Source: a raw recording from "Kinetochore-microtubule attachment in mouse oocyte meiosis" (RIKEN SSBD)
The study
The authors ask how the stability of kinetochore-microtubule attachments is regulated in space and time during meiosis I in mouse oocytes, including the roles of Aurora B/C kinase and of phosphatase.

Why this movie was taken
It is one recording of a set of oocytes expressing an H2B-tagged FRET sensor of Aurora B/C activity; H2B is a histone, so the tag targets chromatin. The set was probably made to follow sensor signal with Aurora inhibition. The archive says 500 nM AZD1152 (an Aurora B-class inhibitor) was added 1.5 h after nuclear envelope breakdown, but the frame of addition is not recorded and this oocyte may be an untreated control. The stage at the first frame is also unrecorded. Left: confocal fluorescence, maximum projection of 5 planes 5 µm apart; green is the donor channel, magenta the acceptor, scaled separately, so hue is not a calibrated ratio. Right: transmitted light, middle plane. 47 frames, about 5.03 min apart, 0 to 231.3 min; field 30 µm. Smoothed, fixed contrast, bleaching uncorrected; whole-field jumps are probably re-centring.

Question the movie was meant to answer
Does the sensor's donor and acceptor signal on chromatin change over time in meiosis, and if so when?

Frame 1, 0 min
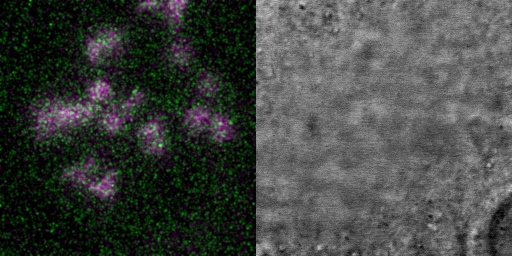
This mouse oocyte is entering or in early meiosis I, with its chromatin condensed but not yet gathered by a spindle. The H2B-tagged sensor marks about ten separate clumps scattered across some 25 µm, fewer than the 20 bivalents a mouse oocyte carries, so some probably overlap or lie outside the imaged planes. They sit in a smooth, granule-poor region bordered by granular cytoplasm, probably the space of the germinal vesicle. No envelope or nucleolus is clear, so I place this near nuclear envelope breakdown but cannot say which side.

Normally, CDK1 activation dissolves the envelope, microtubules assemble around the chromosomes without centrioles, and over hours the bivalents congress and biorient before homologs separate. Aurora B/C phosphorylates outer-kinetochore proteins, loosening microtubule attachments so that errors can be corrected; phosphatases such as PP2A-B56 oppose it and let attachments stabilise. In the widely used sensor design, phosphorylation lowers FRET, raising donor relative to acceptor. Because H2B spreads the sensor along whole chromosomes, it reports the kinase-phosphatase balance over chromatin rather than at kinetochores.

Both channels label the clumps. The acceptor outlines them more distinctly, while the donor is grainier but, averaged over the chromatin, clearly above background. This is the baseline for later change, not a measure of Aurora activity.

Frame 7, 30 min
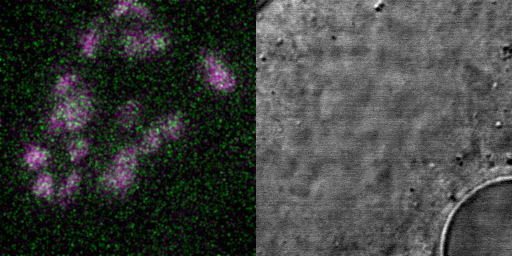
The chromosomes are still scattered and on the move, with no sign that a spindle has gathered them. They span about as much space as at the start, but neighbours change spacing by a few µm between frames, which whole-field re-centring cannot produce. By about 20 min, two clumps on the far side have closed up into one. The large mass opposite them spreads, then partly resolves into smaller clumps by 30 min, although overlap in the projection could exaggerate both changes. An arc of chromatin persists at one edge.

This local shuffling without net gathering fits early prometaphase, when the first microtubules push and pull on chromosomes, but cytoplasmic or nuclear stirring around breakdown could also explain it. Microtubules are unlabelled and still no envelope is clear. A large round inclusion, probably injection oil, moves closer to the chromatin, so the cytoplasm is also shifting.

Neither sensor channel changes consistently beyond noise, so no shift in Aurora B/C balance is evident.

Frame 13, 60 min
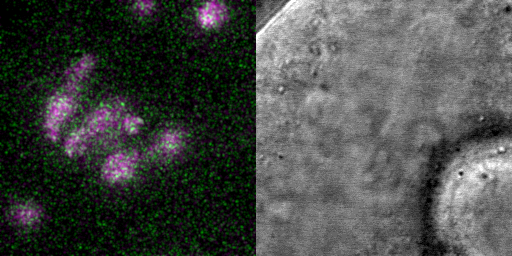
The oocyte is now sorting its chromosomes into a central group, with a few left outside, which fits microtubules assembling into a bipolar spindle. From about 40 min, most chromatin lies in a loose band 15-20 µm long. Outlying clumps toward opposite sides persist, moving from about 23 to 32 µm apart as the core forms. At 50 and 60 min, several bars within the core lie roughly parallel, crossing the band and pointing along the line between those outliers. Bivalents pulled toward opposite poles would look like this, so the outliers may be chromosomes near the poles that have not congressed. The spindle is unlabelled, so its axis is inferred.

This organisation favours prometaphase over nuclear stirring, and makes a start after envelope breakdown more likely than my first note allowed.

Neither sensor channel changes clearly relative to the other; brighter clumps can reflect packing or focus, since the inclusion's rim also changes contrast. No Aurora B/C shift is resolved.

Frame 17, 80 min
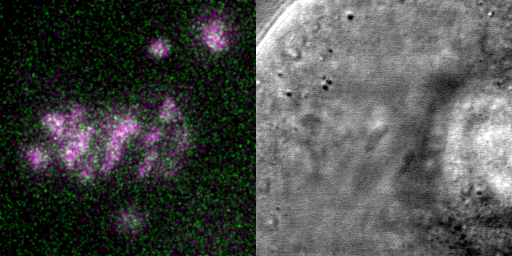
The oocyte is tightening its chromosomes into a band while still exchanging members with the regions outside it, as expected if attachments in prometaphase remain changeable. The outlier on one side moves in between 60 and 70 min and settles at the band's end. From that same side of the band another clump leaves from about 65-70 min, and by 75 min sits about 5 µm outside. The two outliers on the other side stay out.

The band looks blurred and overlapping at 65-70 min, then by 80 min resolves to roughly 19 by 9 µm, with several elongated bars side by side across it. This fits bivalents stretched along a spindle axis, though biorientation cannot be shown without kinetochores or microtubules. The departing clump may have been pulled poleward by an unbalanced attachment. The joining outlier shows that my earlier outliers were not fixed pole markers.

Neither sensor channel shifts consistently relative to the other, so this rearrangement occurs without a resolvable change in chromatin-wide Aurora B/C balance; local kinetochore changes would be missed.

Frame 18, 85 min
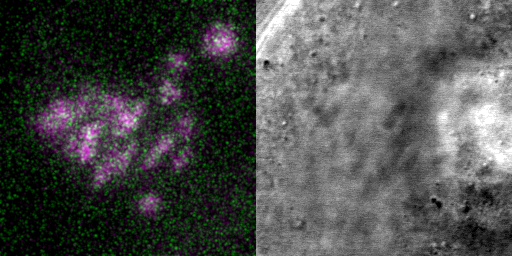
The oocyte keeps its chromosomes in a loose central group but has not settled them into a plate, so attachments are probably still being made and lost. A clump from the band's edge now sits about 4 µm from the nearer of the two outliers on that side, roughly half its earlier distance, and the three form a loose chain. The outlier on the opposite side lies nearer, and the span between the outermost chromosomes shortens from about 24 to 21 µm. Meanwhile the separate clump at the band's end is no longer distinct, probably merged or overlapping with its neighbours.

The band becomes more irregular and slightly deeper, although a few parallel bars remain, tilted more than before. Bivalents being re-oriented by uneven microtubule pulls could do this, but rotation of the unlabelled spindle or tilt in the projection could contribute. The tightening I described at 80 min was therefore not steady progress toward alignment.

Donor and acceptor show no consistent relative shift, leaving Aurora B/C balance unresolved.

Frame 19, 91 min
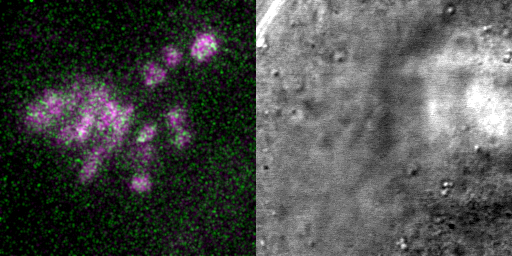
The oocyte's chromosomes are still being repositioned individually, now drawing closer together along the spindle axis I inferred but without forming a plate. The span between the opposite outermost chromosomes falls from about 21 to 18 µm, continuing the shortening seen at 85 min. The chain of three outliers also compacts, from about 8 to 7 µm end to end. These spacings change between neighbours, so re-centring cannot explain them.

Most of the chromatin becomes a compact, poorly resolved mass with one clear bar, while smaller clumps remain apart at the band's other end. There, a bar about 5 µm long becomes a clump roughly half that length and two neighbouring clumps close up. A stretched bivalent released at one attachment could shorten this way, but tilt toward the optical axis would look the same. Probably unbalanced attachments are still turning over, possibly with rotation of the unlabelled spindle.

Both sensor channels look slightly crisper on the outliers, probably from focus, so no Aurora B/C shift is evident.

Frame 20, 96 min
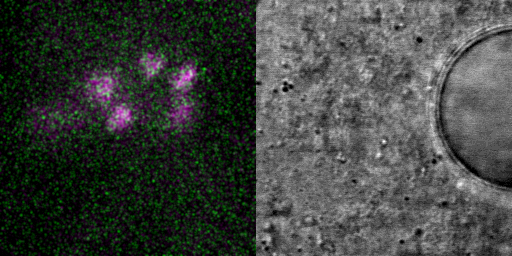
The oocyte has probably not dispersed its chromosomes in these 5 min; the imaging volume has shifted in depth, so only part of the set is now sampled. Most of the central chromatin seen at 91 min is gone, leaving five compact clumps about 3 µm across, spread over about 10 µm, and a faint blurred patch. Chromatin cannot disappear this fast, and the inclusion's rim has gone from blurred to sharp. Its smooth, sharply bounded edge supports injection oil.

The remaining clumps cannot be matched securely to the earlier outliers, so neither congression nor its loss can be read here. Some may be uncongressed bivalents, or bivalents viewed closer to end-on. The oocyte is probably still in prometaphase, by continuity.

Both sensor channels drop together on the chromatin still sampled, each by roughly a quarter, as a depth shift predicts, so Aurora B/C balance remains unresolved. Two other oocytes of the set also jump in depth at about this time, so the disturbance was probably shared, as handling during drug addition could cause; nothing here shows that inhibitor was added.

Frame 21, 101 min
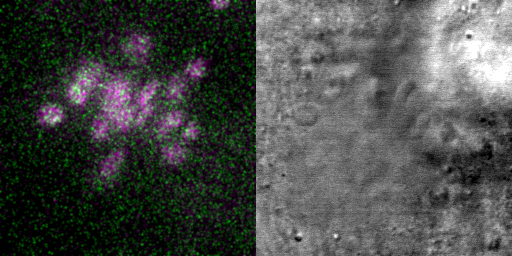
The oocyte still has its chromosomes condensed and unaligned, probably in prometaphase, and their return within 5 min supports my reading of 96 min as a depth shift rather than dispersal. About a dozen clumps are now resolved: a dense central group surrounded by others on all sides over roughly 20 by 17 µm, plus one further out at the field's edge. In transmitted light, curved bars and rounded outlines coincide with several clumps, so some bivalents lie in that plane, beside or within a smooth, granule-poor area. That area may be the spindle, which excludes organelles.

Compared with 91 min, the set looks looser and less band-like. Attachments may have been lost, but a tilted spindle or a different sampled depth could produce the same pattern, and individual chromosomes cannot be followed across the jump.

Donor is more visible than at 96 min on some clumps, especially at one side, but the changed depth prevents reading this as an Aurora B/C shift.

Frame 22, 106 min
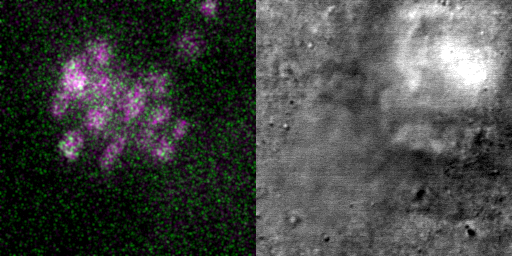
The oocyte is drawing most chromosomes into a more compact group while its dense core opens out, so prometaphase rearrangement probably continues without a plate. The main group shrinks from about 20 by 17 µm to 16 by 15 µm, and the unresolved centre separates into several clumps and short bars lying in different directions. Three clumps at one edge keep nearly the same spacing, arguing against a complete resampling like that at 96 min. Against that stable trio, a peripheral clump appears to move 2-3 µm outward, leaving it about 5 µm from the far outlier instead of 8 µm.

Uneven microtubule forces on bivalents with changeable attachments could gather some and pull others away. A tilting spindle or modest focus change could also contribute, especially since the curved bars in transmitted light are no longer clear.

Donor and acceptor are both strong on one edge clump, probably from overlap or packing; no consistent Aurora B/C shift is resolved.

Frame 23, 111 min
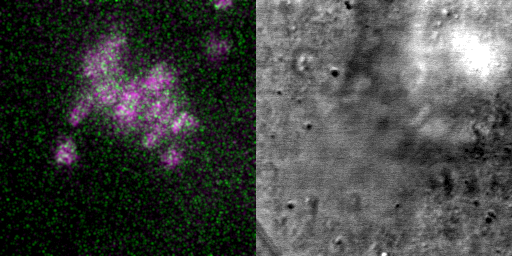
The oocyte is packing its central chromosomes together while those at the margins spread apart, so it still looks like prometaphase without alignment. Several clumps that were distinct at 106 min now run together into an irregular core, and the bar at its lower margin is no longer separate. Meanwhile the nearer outlier sits about 22 µm from the clump at the opposite edge, up from about 18 µm, and that clump now stands alone. The pair of outliers and the pair at the opposite edge turn in opposite senses, so re-centring or a simple in-plane spindle rotation cannot explain the changes.

Poleward pulls on unbalanced bivalents probably compete with forces gathering the rest. However, part of the group is more diffuse and the transmitted-light texture has changed, so spindle tilt or a depth shift may exaggerate both trends.

The bright edge clump has faded in both channels, supporting overlap or focus as the cause of its brightness; no Aurora B/C shift is resolved.

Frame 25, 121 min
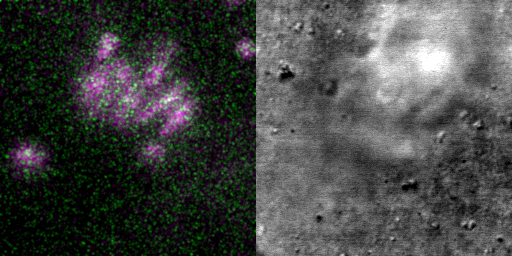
The oocyte is gathering its central chromosomes while outliers on opposite sides are carried farther apart, probably along its spindle axis. The span between these two outliers grows steadily, from about 22 to 25 to 28 µm, too large for whole-field re-centring. The gap between the core and the isolated edge clump nearly doubles, from about 5 to 9 µm, as the short bar that lay between them joins the core.

Inside the core, two arms with a cleft between them at 116 min close into a fuller mass by 121 min. Two or three bars then lie side by side, pointing roughly along the line between the outliers, and matching streaks in transmitted light support real elongated bivalents. They may be stretched between poles, whereas the outliers are probably pulled mainly toward one pole. A farther clump at the field's edge keeps about 16 µm from the group's centre throughout, so uniform spindle elongation is a less likely cause of the wider span than movement of individual chromosomes; a tilted spindle rotating into the plane could still contribute. Two clumps still protrude, so this is not a plate.

No consistent donor-acceptor shift accompanies this rearrangement.

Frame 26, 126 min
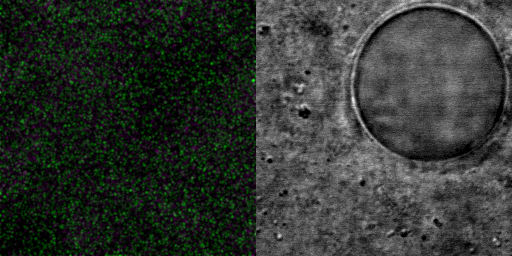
The oocyte's chromosomes have almost certainly not vanished or decondensed in 5 min; the imaged volume has moved off them, as at 96 min but further. Both the core and the outliers are missing in both sensor channels, while the oil droplet, blurred to a bright lens-like spot at 121 min, is now cut sharply near its widest part, about 18 µm across. Granular cytoplasm surrounds it. As the five planes cover about 20 µm in depth, the chromosomes probably lie at least 10 µm above or below the middle plane. Loss of sensor or degradation would not bring the droplet into focus.

Congression, outlier movement and Aurora B/C balance therefore cannot be read here, and the oocyte is in prometaphase only by continuity. With the droplet this close to the chromatin in projection, the smooth area I offered as spindle at 101 min may partly have been its blurred image. Handling could have caused the shift, but drug addition is not shown.

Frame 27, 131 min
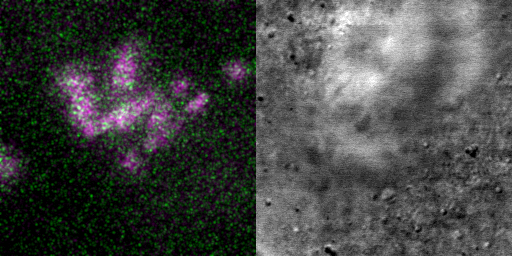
The oocyte still has condensed, unaligned chromosomes in prometaphase, and their return within 5 min confirms that at 126 min the imaged volume had simply moved off them. The oil droplet blurs again as the chromatin reappears, as a depth shift predicts.

The chromosomes form an open, irregular group about 14 µm across, where at 121 min I described a fuller core. Two arms of chromatin join at an angle, a separate bar about 5 µm long lies in the gap between them, and smaller clumps trail away on the other side. Outliers on opposite sides are about 29 µm apart, close to the 28 µm before the gap, so some chromosomes probably remain far out, though their identity cannot be carried across it. Attachments may have been lost and remade, loosening the core, but spindle tilt or a different sampled depth could look the same.

Donor is clearest on the densest arms, where acceptor is also strong. This fits more chromatin in the projection and gives no evidence of an Aurora B/C shift.

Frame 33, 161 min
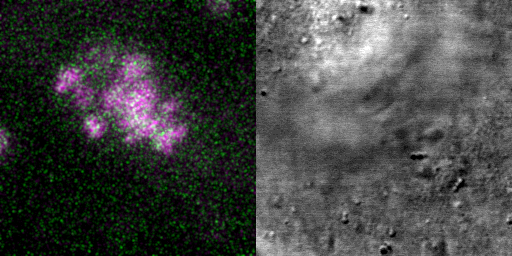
The oocyte is drawing more chromosomes into its main group, but the group is compact rather than plate-like and some chromosomes still lie outside. The two arms break up by 136 min, and at 141 min several bars lie in parallel, suggesting bivalents stretched along a common spindle axis. From about 141-146 min, two outliers on one side close in and by 156 min merge or overlap with the group's end. By 161 min most chromatin lies in a dense group about 14 by 10 µm, shorter and deeper than the band seen at 80 min. Short streaks in transmitted light overlap it and run along the earlier bar direction.

Probably more bivalents have gained balanced attachments, but rotation or tilt of the unlabelled spindle could also compact the projection. Two clumps remain beside the core. Far clumps persist at opposite field edges about 30 µm apart, each about 16 µm from the group's centre, as if held near opposite poles; one differs from the outlier measured at 131 min, which has joined the group.

Donor looks clearest where chromatin is densest; no consistent Aurora B/C shift is resolved.

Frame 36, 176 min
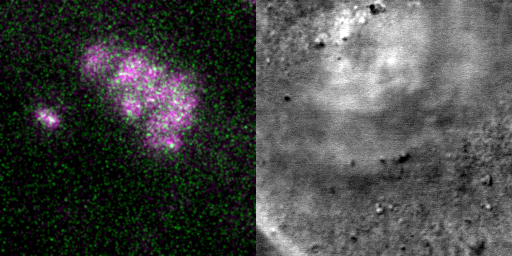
The oocyte is gathering more of its chromosomes into one band, but not steadily and not yet into a plate. At 166 min the core bends into an arc with separate clumps in its hollow, and by 171 min it spreads and blurs. By 176 min most chromatin lies in a band about 15 by 8 µm. One clump that had stood apart now borders the band, and another lies against its end, so bivalents are probably still being recruited, although spindle tilt could also close these gaps.

The clump now standing alone beside the band is probably the far outlier previously at the field edge, brought into view mostly by re-centring. It also draws about 1.5 µm nearer the bordering clump, a change re-centring cannot produce, but one step does not establish congression. The opposite outlier has largely left the field.

Both sensor channels are strong on the lone clump; no consistent Aurora B/C shift is resolved.

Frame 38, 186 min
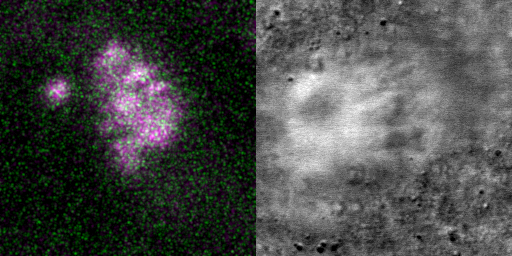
The oocyte is drawing its isolated outlier toward the chromosome band, and the approach first seen at 176 min continues, so congression is now more likely than a one-frame fluctuation. The lone clump holds its spacing at 181 min, then moves about 1 to 1.5 µm nearer several band clumps by 186 min, a relative change that re-centring cannot cause. It faces one side of the band, as expected of a bivalent lying near one pole, where capture by microtubules from the other pole could draw it inward.

The bordering clump joins the band, but the opposite end bends out at 181 min as a tail that remains at 186 min, so this is still not a plate. The band swings steeper and its centre blurs, probably from spindle rotation or tilt. Faint streaks in transmitted light coincide with the chromatin and cross the band, so they are probably stretched bivalents. The pale area around them is at least partly the blurred oil droplet, so it does not outline the spindle.

Both sensor channels are softer on the lone clump, probably from focus; no consistent Aurora B/C shift is resolved.

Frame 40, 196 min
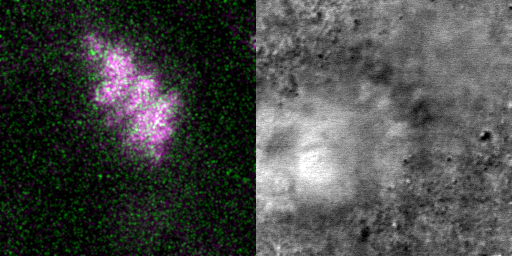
The oocyte is bringing its chromosomes into a narrow band, about as plate-like as at 75-80 min but with fewer left outside, and has probably recruited the lone outlier. By 191 min an elongated clump, probably that outlier, lies just beyond one end of the band. Its spacing to the nearest band clump has fallen from about 7 to 4-5 µm, and by 196 min it forms a faint tip touching the band. Capture by microtubules from the opposite pole would pull a bivalent in this way, although band rotation or tilt may have helped close the gap.

The tail at the other end separates at 191 min, then is drawn in, and the band narrows from about 9 to 7 µm while staying about 17 µm long. Dark marks in transmitted light coincide with it. Smoother cytoplasm lies along one face, as a spindle would produce; the other face is hidden by the blurred oil droplet. The band's edge remains uneven, and a faint acceptor spot at the field edge, about 16 µm from the band's centre, suggests that a chromosome remains uncongressed on the side away from the droplet.

Both sensor channels brighten together by about a tenth as the chromatin packs, with no consistent relative shift.

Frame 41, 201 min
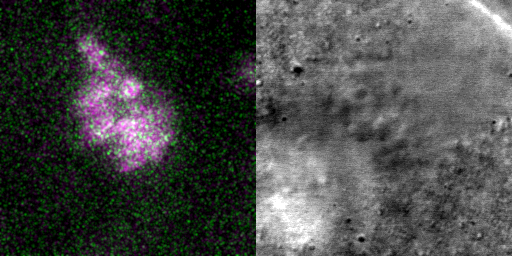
The oocyte is beginning to lose the narrow band it showed at 196 min, so its chromosomes have not settled into a plate. The main group widens only by about 1 µm, but a darker hollow opens between two lobes, with a small clump beside it. The tip becomes a more distinct, narrow projection. If this is the recruited outlier, it touches the group without being integrated. Turnover of unbalanced attachments could reopen the group, but a spindle tilting to show the plate more face-on would look the same.

Short parallel streaks in transmitted light still overlap the chromatin and cross the former band's long axis, supporting stretched bivalents. The chromatin now clearer at the field edge, still about 16 µm from the group's centre, strengthens the case for an uncongressed chromosome on that side. A bright boundary beyond the smooth cytoplasm is probably the oocyte surface. Between about 186 and 201 min the oil droplet falls roughly 10 µm behind the chromosomes on the side away from this boundary, so the set has moved relative to it or the oocyte has rolled; directed spindle migration cannot be inferred.

No consistent donor-acceptor shift is resolved.

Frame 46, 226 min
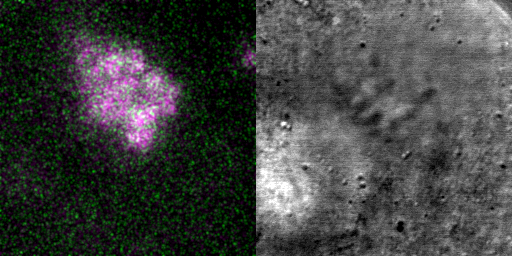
The oocyte keeps its chromosomes in one broad, unsettled group, and no homologs separate. The edge clump stays at the margin rather than integrating: it protrudes on a thin, variable link through 216 min, the link thins further by 221 min, and by 226 min the clump is only a blurred shoulder on the group, having moved inward or left focus. Hollows inside the group open most clearly at 216 min, then partly fill, leaving it about 15 by 11 µm with another clump protruding at the opposite end. Attachments are probably still turning over, although spindle tilt could reshape the projection too.

The far chromosome is almost fully in view at 216 min and stays about 8-9 µm from the group's near edge and 16 µm from its centre, so it is not congressing over these 25 min. It has kept that distance since at least 161 min, turning as the band turned, as expected of a chromosome held near one pole. Clearer parallel streaks at 226 min point roughly toward it, consistent with bivalents stretched along the same spindle axis. The curved boundary beyond supports my reading of it as the oocyte surface.

Donor and acceptor show no consistent relative shift.

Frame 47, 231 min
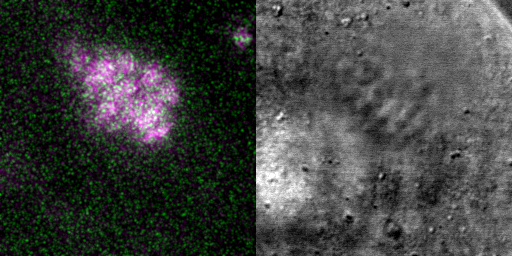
The oocyte ends the recording with its chromosomes still in a broad, uneven group, probably in prometaphase and with no homologs separating. The group remains about 16 by 11 µm, so it has not tightened into a plate, although the clump that protruded at one end is less prominent. The blurred shoulder at the other end shows again as a clump, so the edge chromosome had stayed at the margin rather than been lost.

The group's long axis and the direction to the far chromosome both turn the same way by about 10-15°, as expected if the whole spindle rotated. That chromosome stays about 8-9 µm from the group, probably held near a pole. Several evenly spaced streaks now cross the chromatin, the best evidence yet for bivalents stretched side by side, although focus helps.

Donor and acceptor show no consistent relative shift to the end. Without calibrated ratios, this neither proves steady Aurora B/C activity nor shows whether inhibitor was added.

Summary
This oocyte spends the recording trying to align its chromosomes without settling them or separating homologs. Condensed chromatin is scattered over about 25 µm at 0 min and shuffles locally until about 40 min, when most gathers into a loose central group with outliers. This probably marks spindle assembly, but microtubules are unlabelled.

The group then repeatedly tightens and loosens: band-like at 75-80 min, irregular by 91, fuller at 121, open at 131, compact at 161, a narrow band again at 196, then broader from 201 to the end. Outliers lie near both presumed poles. One probably rejoins the band between 176 and 196 min; another stays about 16 µm from the group's centre through to 231. Depth shifts at 96 and 126 min interrupt tracking. Three other oocytes of the set separate their chromosomes or form a polar body within the same recording time, so this one is slower or started later.

Changeable microtubule attachments would explain this behaviour, though spindle tilt explains some of it. From other work, Aurora B/C destabilises incorrect attachments and PP2A-B56 stabilises attachments in mouse meiosis (PMC7787666). That control was not observed here.

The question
Both channels change in brightness, but not relative to each other. Averaged over chromatin, donor and acceptor stay flat to about 25 min, rise together by about a quarter to a third by 50-90 min, hold to about 145 min, then climb to nearly twice their starting value by 196 min and level off. Summed over the field, most of the gain comes before about 90 min, when more chromosomes also enter the imaged volume. The late climb is mostly packing, as the summed signal then rises only about 5-15%. Sensor accumulation could add to both.

The donor-to-acceptor ratio of the displayed signals stays within a few percent in most frames, with a slow fall of about 6% and no step at the gathering of 40-60 min, the depth jump at 96 min or the band at 196 min. In the three other oocytes the same measure rises by roughly 6-10% around chromosome separation, so a change of that size sustained over several frames should have been visible here. Uncorrected bleaching, packing and separate scaling mean this is not a calibrated measure of Aurora B/C. The depth jump near 91-96 min is shared with two other oocytes, which could be handling, but the movie cannot show whether inhibitor was added.

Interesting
1. A far chromosome is seen about 16 µm from the group's centre in most frames from 101 to 231 min, roughly perpendicular to the group's long axis and turning with it. It may be held near one pole by unbalanced attachment. Confidence is moderate for persistence, since it often lies at the field edge, and low for the cause. Tubulin and kinetochore labels, then cold treatment and fixation, would test it.

2. The group tightens and loosens repeatedly, at 80-91, 121-131 and 196-206 min. Attachments may be made and lost over tens of minutes, or the spindle may tilt. Confidence is moderate for the shape changes, low for turnover. Deeper, finer volumes with kinetochore tracking would separate these, and varying Aurora B/C or PP2A-B56 activity would test the mechanism.

3. The chromosome set passes across the oil droplet, which lies on one side of it at 75-101 min and the other after about 196 min, while the probable oocyte surface appears beyond three different sides in turn. At 231 min the far chromosome lies about 2 µm, in projection, from this surface and the group's centre about 17 µm away. The spindle may be moving toward the cortex, or the oocyte may be rolling. Confidence is moderate for the relative movement, low for migration. Whole-oocyte imaging with membrane, actin and tubulin labels would test it.

